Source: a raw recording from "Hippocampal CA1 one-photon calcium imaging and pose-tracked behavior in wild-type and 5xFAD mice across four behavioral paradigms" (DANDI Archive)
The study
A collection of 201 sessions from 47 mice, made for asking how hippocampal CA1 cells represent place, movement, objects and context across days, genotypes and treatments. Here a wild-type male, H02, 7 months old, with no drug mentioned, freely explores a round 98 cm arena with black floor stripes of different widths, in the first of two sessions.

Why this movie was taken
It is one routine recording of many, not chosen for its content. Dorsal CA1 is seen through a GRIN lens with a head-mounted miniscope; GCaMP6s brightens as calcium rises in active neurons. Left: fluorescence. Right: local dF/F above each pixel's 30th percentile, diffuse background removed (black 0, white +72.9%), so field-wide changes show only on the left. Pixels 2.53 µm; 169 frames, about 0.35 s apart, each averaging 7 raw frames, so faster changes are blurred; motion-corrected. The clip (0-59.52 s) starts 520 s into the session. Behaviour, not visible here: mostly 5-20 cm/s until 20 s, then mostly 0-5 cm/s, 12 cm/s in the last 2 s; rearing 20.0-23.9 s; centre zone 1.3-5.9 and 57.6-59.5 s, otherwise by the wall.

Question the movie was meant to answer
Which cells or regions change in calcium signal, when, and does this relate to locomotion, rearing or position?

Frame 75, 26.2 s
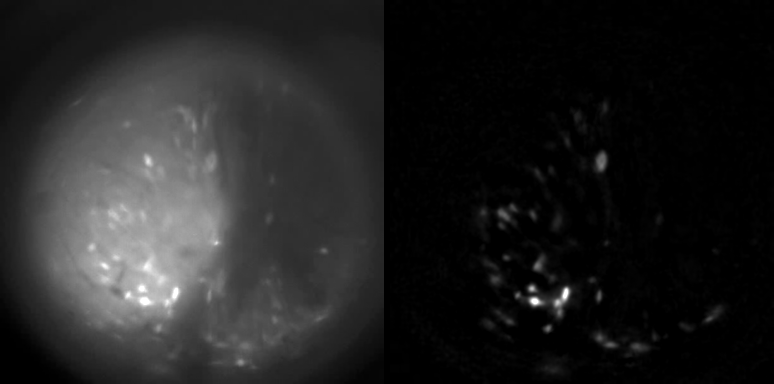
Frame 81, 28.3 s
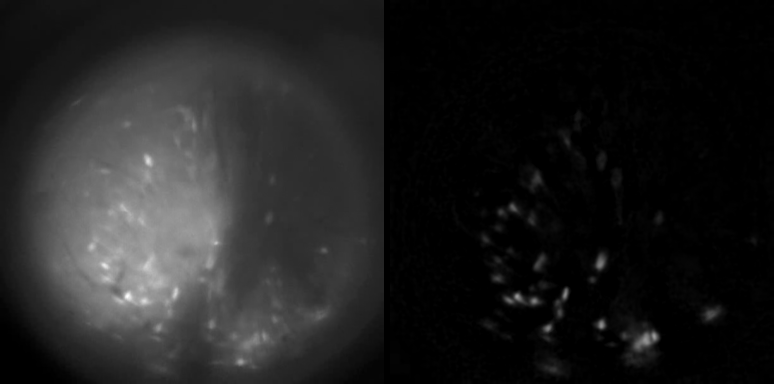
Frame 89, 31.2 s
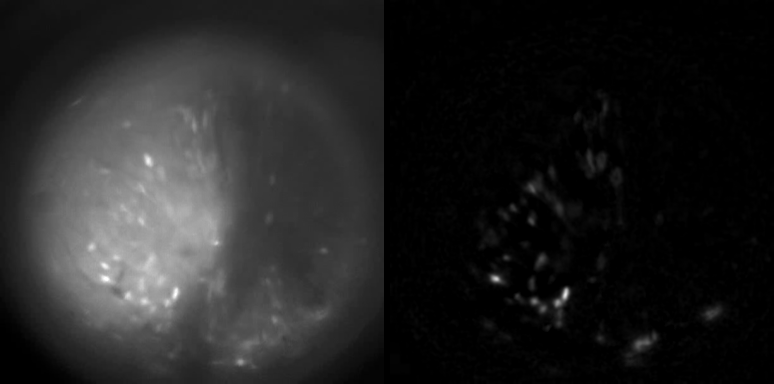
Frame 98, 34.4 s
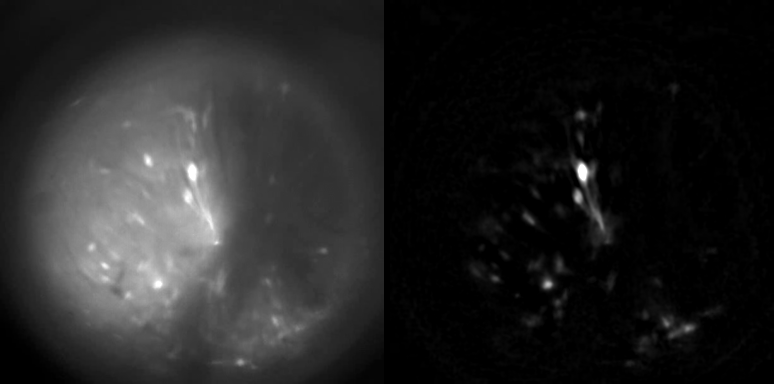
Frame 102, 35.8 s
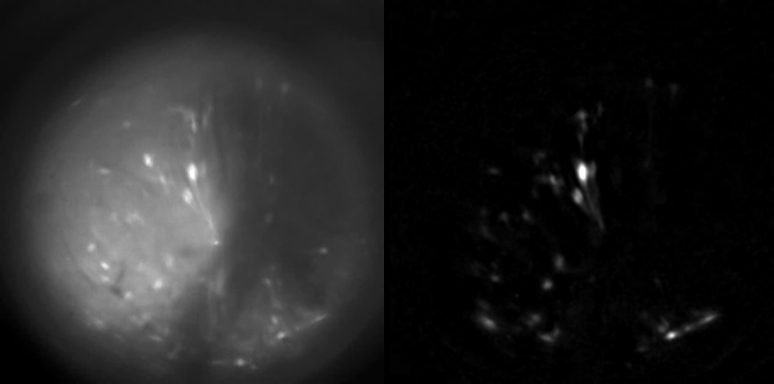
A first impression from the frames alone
A small cell shows the opposite pattern to the run-linked candidates: dark while running, lit for much of the slow period. Seen: this spot is not evident in the 0-20 s frames. It appears about 22 s and is visible again in many frames from 23.7 to 56 s, in dF/F and faintly in raw fluorescence. It is weak or absent around 34-37 s and hard to find at 59.2-59.5 s, when the mouse moves faster. The notes mention only its onset. Over the same switches, the isolated dim-half cell and the far-rim cell go the other way. Known: some hippocampal interneurons and a minority of pyramidal cells are more active during immobility. Inference: the field may contain a reciprocal run-on/run-off pair of cell types. One stop and one restart cannot separate this from rearing, time or slow focus drift.

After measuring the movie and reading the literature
A hippocampal cell that dims during running
One small cell in a mouse's hippocampus glows more when the mouse slows or stops and dims when it runs fast, and a spot at the same place does the same, more weakly, in a recording a week later.

First, what is missing. One-minute clips cannot give the whole-session regression, position is not available, and nothing marks cell type. At the final restart, where the first reader saw the cell vanish, it only slides from about 16.5 to 15 counts.

What is seen is one small spot in the dim half of CA1 that behaves as a run-suppressed cell. It is present in raw fluorescence; against a surrounding ring it averages -3% dF/F in the first 20 s and +8% in the later slow period, with frame noise near 1%. It follows speed with about a second's delay (rho -0.79) and in a graded way: 17, 14.5, 9.6 and 8.2 counts from slowest to fastest bins. It is not silent for 20 s: it flashes at 12-13.5 s, after a brief slow-down amid running, which gives more than one stop to judge by.

Focus and motion are unlikely. A steady spot 38 pixels away hardly changes, the cell keeps its width, and the relation survives removal of ring brightness, sharpness and time. Of 107 empty patches nearby, none is strongly negative in both clips. I measured the raw panel, so the baseline of the dF/F display cannot make it; the short excerpt could flatter it.

The independent test is the same mouse a week later, on another floor. A spot at the same place falls in fast running and rises at pauses: lagged rho -0.56, -0.41 without lag. Over both clips the signal moves against speed in 16 of 17 large speed steps, though only 10 of these changes clearly exceed 1 count. The effect is small there. Within the slow parts alone neither clip is significant, and signal change does not track speed change without lag. A rear amid running in that clip comes with low signal, so rearing is not the driver.

Are there reciprocal cell types? Opposite speed preferences are shown: three run-on cells in the same half. Types are not, and after removing speed this cell and the clearest run-on cell are anticorrelated in one clip only. Among 48 matched spots, 35 keep their sign; 6 of 10 run-off and 7 of 12 run-on spots keep their preference and none of the 22 flips, in one mouse. Two other mice have run-off spots beyond chance, one marginally.

This is known biology. The nearest paper opened, PMC9209472, reports 17% of CA1 GABAergic cells negative to speed and speed coding kept across days; VIP long-range and putative SOM cells share the sign. Only the individual case is new. No source paper was found.

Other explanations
Focus, motion, background or processing (about 7%). For: dim one-photon field; the annulus moves opposite to the spot in clip 1; 0.6 px centre difference between bright and dim frames; shift rho up to -0.21 in clip 2. Against: static neighbour steady, width unchanged, 0 of 107 empty patches < -0.5 in both clips, survives covariates. Processing: I used the raw panel, so the 30th-percentile baseline and clipping cannot create it; averaging 7 frames only blurs; rigid correction is <1 px. Lossy compression affects empty patches too. The 1-min excerpt limits independent episodes and cannot be excluded as flattering the correlation.

Rearing (about 3%). For: onset and maximum at the 20-24 s rear. Against: lit for long periods with no rear; in clip 2 low in the 19.9-21.3 s rear (6.8 counts), unchanged at 27.9 s, but high at 57.5 s (12.1).

Place or wall proximity (about 8%). Speed and position covary; not separable here. Against: repeated episodes on two floors.

Elapsed time (about 2%). Against: several reversals; time-partialled rho -0.70 and -0.53.

Reciprocal inhibition between run-on and run-off cells. Untested. Target v (267,281): raw -0.83 and -0.41; speed removed, -0.43 in clip 1, -0.01 in clip 2. Shared dependence on speed is enough in clip 2.

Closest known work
Nearest: PMC9209472 (opened by passage). Miniscope imaging of CA1 VGAT and CAMK2A cells in freely exploring mice: positive and negative speed cells by circular shuffle, 17% of VGAT cells negative, speed encoding kept across days. Same: method, region, sign, stability. Differs: known cell class and large sample; here one unidentified cell, a week and a changed floor. Left as new: only this individual case. It cites Arriaga & Han 2017 (14% of PV, 19% of SOM interneurons more active in immobility) and Dudok 2021 (CCK basket cells); neither was found or opened.

PMC6261953 (opened by passage): VIP long-range cells, 'theta-off', higher calcium in quiet wakefulness than running. Same sign; differs in head fixation, cell identity and LFP.

PMC6989659 (opened by passage): rat units; about a third of putative SOM hippocampal interneurons show negative speed modulation. Differs in method and species.

PMC13400744 (abstract only, not opened): CA1 place cells during immobility; a pyramidal alternative.

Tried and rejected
Shift, width, sharpness, field mean and time as the cause: not supported. Empty-patch control added on review: 0 of 107 match in both clips. Rearing: clip 2 argues against it. Mutual opposition with run-on cells: absent in clip 2 once speed is removed, -0.43 in clip 1. Spots (258,82) and (284,88) as companions: one large event per clip, and a sign change, so being bright after 20 s is not enough. Displaced matching as a control gave only 5-17 pairs, rho -0.41 to +0.50: uninformative. Change in signal against change in speed, 2-s bins without lag: +0.05 and -0.26, both non-significant, which goes against a fast, strict speed code. rec_16240026 and rec_16239976 were not opened.

